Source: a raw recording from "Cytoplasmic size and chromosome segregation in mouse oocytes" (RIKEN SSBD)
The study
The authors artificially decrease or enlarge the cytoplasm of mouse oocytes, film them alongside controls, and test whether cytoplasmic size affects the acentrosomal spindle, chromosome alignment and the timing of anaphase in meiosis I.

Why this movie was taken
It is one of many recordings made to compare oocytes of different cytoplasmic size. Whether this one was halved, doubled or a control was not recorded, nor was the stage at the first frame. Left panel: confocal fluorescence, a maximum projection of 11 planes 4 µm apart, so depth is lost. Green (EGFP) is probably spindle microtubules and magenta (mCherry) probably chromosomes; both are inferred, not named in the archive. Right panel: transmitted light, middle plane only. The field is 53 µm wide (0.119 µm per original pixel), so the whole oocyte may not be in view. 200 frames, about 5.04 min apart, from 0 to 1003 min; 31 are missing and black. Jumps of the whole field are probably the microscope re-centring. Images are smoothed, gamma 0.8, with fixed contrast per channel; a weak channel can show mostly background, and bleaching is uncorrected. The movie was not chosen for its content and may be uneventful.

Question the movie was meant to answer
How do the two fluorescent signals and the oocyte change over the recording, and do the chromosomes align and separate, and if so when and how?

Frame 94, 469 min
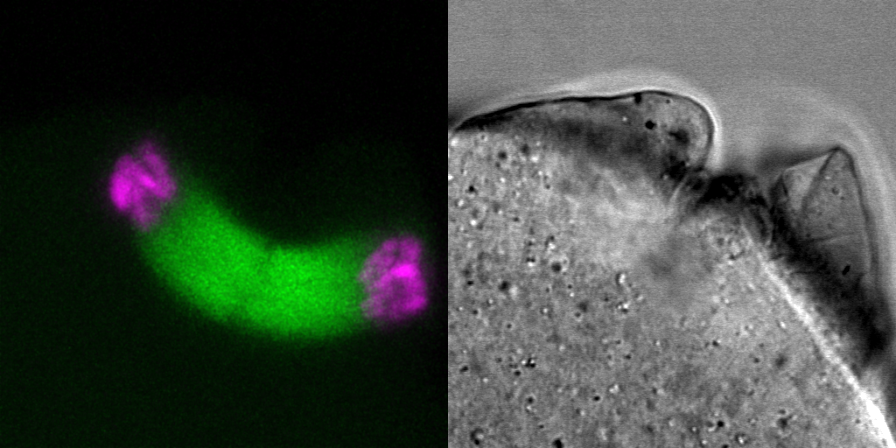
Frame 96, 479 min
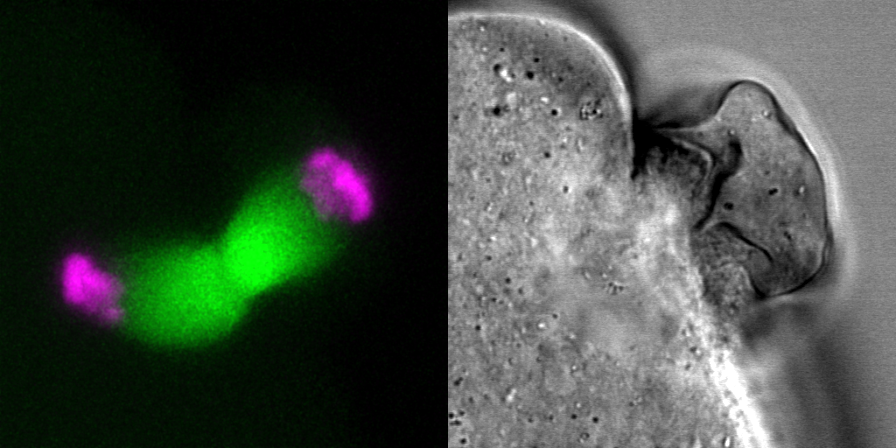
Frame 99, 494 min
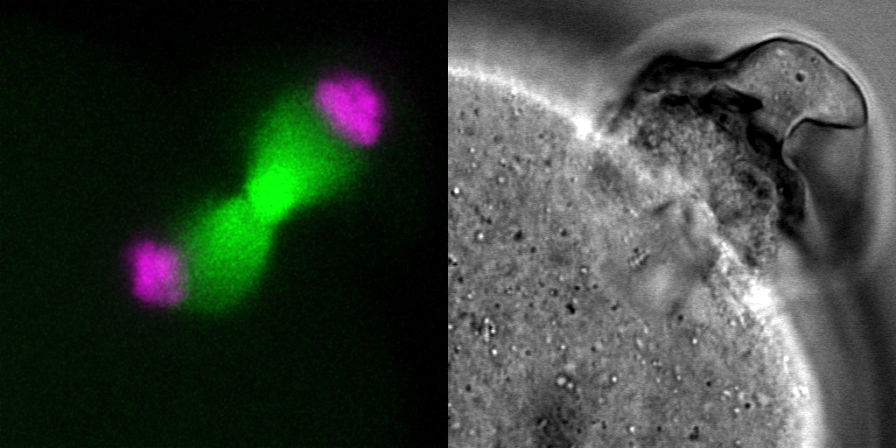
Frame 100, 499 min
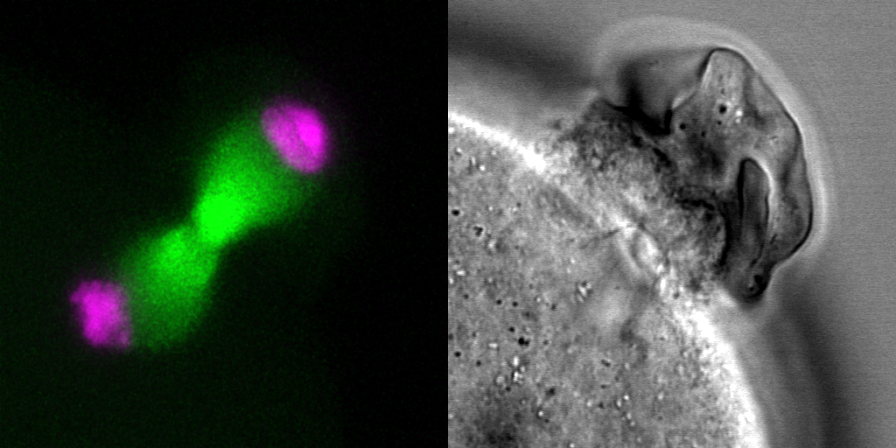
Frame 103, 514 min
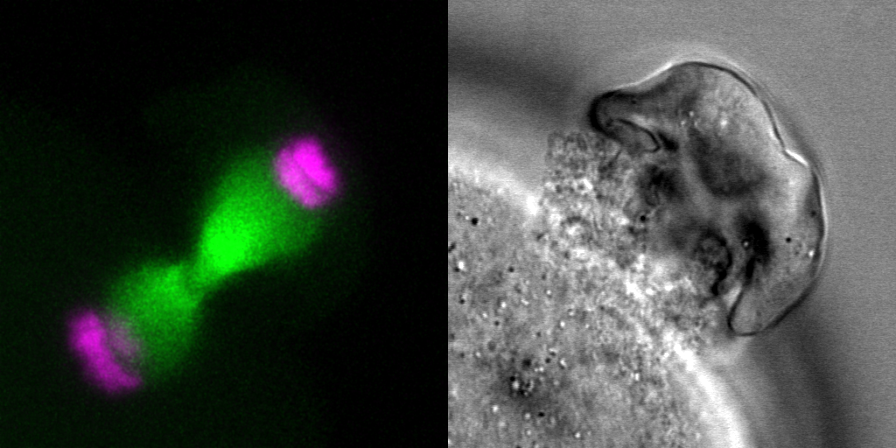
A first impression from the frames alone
A surface-parallel meiosis I spindle raises two bulges, then swings so that only one is kept. Seen: at 454 min each separating chromosome set has its own clear cortical bulge. By 479 min one bulge has become rounded and granular, the other encloses a chromosome set, and the spindle has swung about 40°. Established: double bulging followed by rotation is described for mouse anaphase II (PMC8448345), whereas meiosis I spindles usually reach the cortex roughly perpendicular to it. Inference: an off-centre germinal vesicle close to the cortex may let the spindle stay parallel, so symmetry is broken after anaphase onset instead of by migration before it. What decides which set is expelled is open.

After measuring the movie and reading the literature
Two egg bulges, only one becomes polar body
In two of four filmed mouse eggs, the first meiotic spindle lay nearly flat under the surface as it divided, two bulges rose beside it, and the spindle swung upright so that one bulge became the polar body while the other sank or shrank, a sequence well described for the second division.

What could not be tested comes first. The force mechanism was not imaged or perturbed, depth is lost in the projection, and the effect of nuclear position or cell manipulation on spindle angle cannot be judged from four movies.

A mouse oocyte normally moves its first meiotic spindle to the surface pole-first. The second spindle lies flat, and when it divides both chromosome sets lift the surface before the spindle turns and one bulge regresses. Two of four oocytes here did something similar in the first division; one more is suggestive and one cannot be scored.

In the main oocyte the spindle lay 1-5° from the surface tangent, 13-14 µm deep. The sets parted at 449 min as the surface flattened; five minutes later two domes stood with a cleft over the midzone. They are sharp in the unprojected middle plane and also in the projected outline, so neither projection nor focus alone made them. The spindle bowed inward by up to 5.2 µm, then turned: 47° in 15 min and 67° by 499 min. Rolling of the cell does not explain this, because relative to the cell the spindle ended 83-90° from the line across the polar-body neck in 11 of 11 frames. One set withdrew to 24 µm while the other stayed about 5 µm from the outline. The left bulge merged with the oocyte; the right became the polar body.

The second oocyte, probably a fused double, started more obliquely (15-21° off the tangent at metaphase), raised two bulges, swung by 41° and kept one, while the smaller shrank to a bleb.

What decides the winner stays open, and my evidence for a late choice is weak. In the main oocyte the two sets were equally far from the surface to within 1.6 µm until 464 min at every threshold, but the eventual winner was already nearer by about 1 µm at 454 and 459 min. In the second oocyte the expelled set was nearer from early anaphase. A small initial tilt, or one hidden in depth, could have preset the result.

The likely cause, by analogy, is the contest between midzone furrow and chromosome-driven protrusion worked out in meiosis II (PMC8448345, PMC3179692). The nearest meiosis I paper, PMC6168559, already reports non-perpendicular spindles, one-sided furrowing and asymmetric division when one pole anchors, and cites a contested earlier claim of rotation. What is left is two domes over one meiosis I spindle with one regressing, in two oocytes. Its movies and the source paper's full text were not available, so this remains a new case of a known kind.

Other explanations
1) Rolling or re-centring as sole cause of the swing (about 2%). Against: in the cell's own frame the spindle goes from 1-5° off the tangent to 83-90° off the neck line, and the sets move unequally from the outline. Partial roll remains possible: body focus changes at frames 92-96, and texture registration failed at the key steps.
2) Second bulge is a bleb or focus effect unrelated to the second set (about 4% main, 10% L30). Against: adjacent to the second set, in both single plane and projection, appears with the first within one frame. In L30 the losing bulge is smaller and its set stays 20 µm from the outline at frame 81, which makes the pairing weaker.
3) Spindle already perpendicular in 3D (about 2%). Against: 29 µm projected length and 1-5° to tangent.
4) The expelled set was preset. Not excluded and favoured by part of the data: in L30 the expelled set was nearer the surface from early anaphase (14.5 against 16.4 µm, then 15.1 against 20.0); in the main oocyte it was nearer by 1.0 and 0.8 µm at 454 and 459 min.
5) Cell manipulation or an absent zona (no zona seen by eye in the main movie) favours double bulging. Not excluded.

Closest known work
PMC6168559 (opened), nearest, mouse meiosis I: non-perpendicular spindles near the cortex, early one-sided furrow (n=11), mean midzone-to-cortex distance 7.1 µm (n=14), and asymmetric division when one pole anchors after anaphase onset (n=13; caption of Fig. 8f suggests the nearest case). It cites Elbaz 2010 (not opened) for a parallel first spindle that rotates through 90° after anaphase, as contested, and says it was unknown for meiosis I whether protrusion precedes spindle entry. Left as new: two domes over one meiosis I spindle with regression of one, not mentioned in the passages read.
PMC8448345 (opened): the same sequence and a force model in anaphase II.
PMC3179692 (opened): cap protrusion plus one-sided furrow rotates the spindle, meiosis II.
PMC3690527 (opened): Cdc42 in two protrusions in anaphase II; dispensable for first polar body emission.
PMC7341875 (opened for orientation terms only): post-anaphase spindle movement in meiosis I; no rotation passage found.

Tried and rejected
ORB texture registration for body roll: no usable fit at the key steps 93-96; replaced by angle to the polar-body neck line, which worked. Circle fits of the cortex: picked granules in early frames and misfit a non-circular front; replaced by local tangents. Two-cluster chromosome distances at metaphase are meaningless and ignored. L30 frames 82-90 partly lose the lower set at the field edge: frames 85-87 give false chords, and the necks at 82, 83, 89 and 90 touch the field edge, so they are not used. Green saturates from frame 94, which affects brightness, not geometry. The earlier claim of near-perfect symmetry before a late choice was narrowed after checking L30.

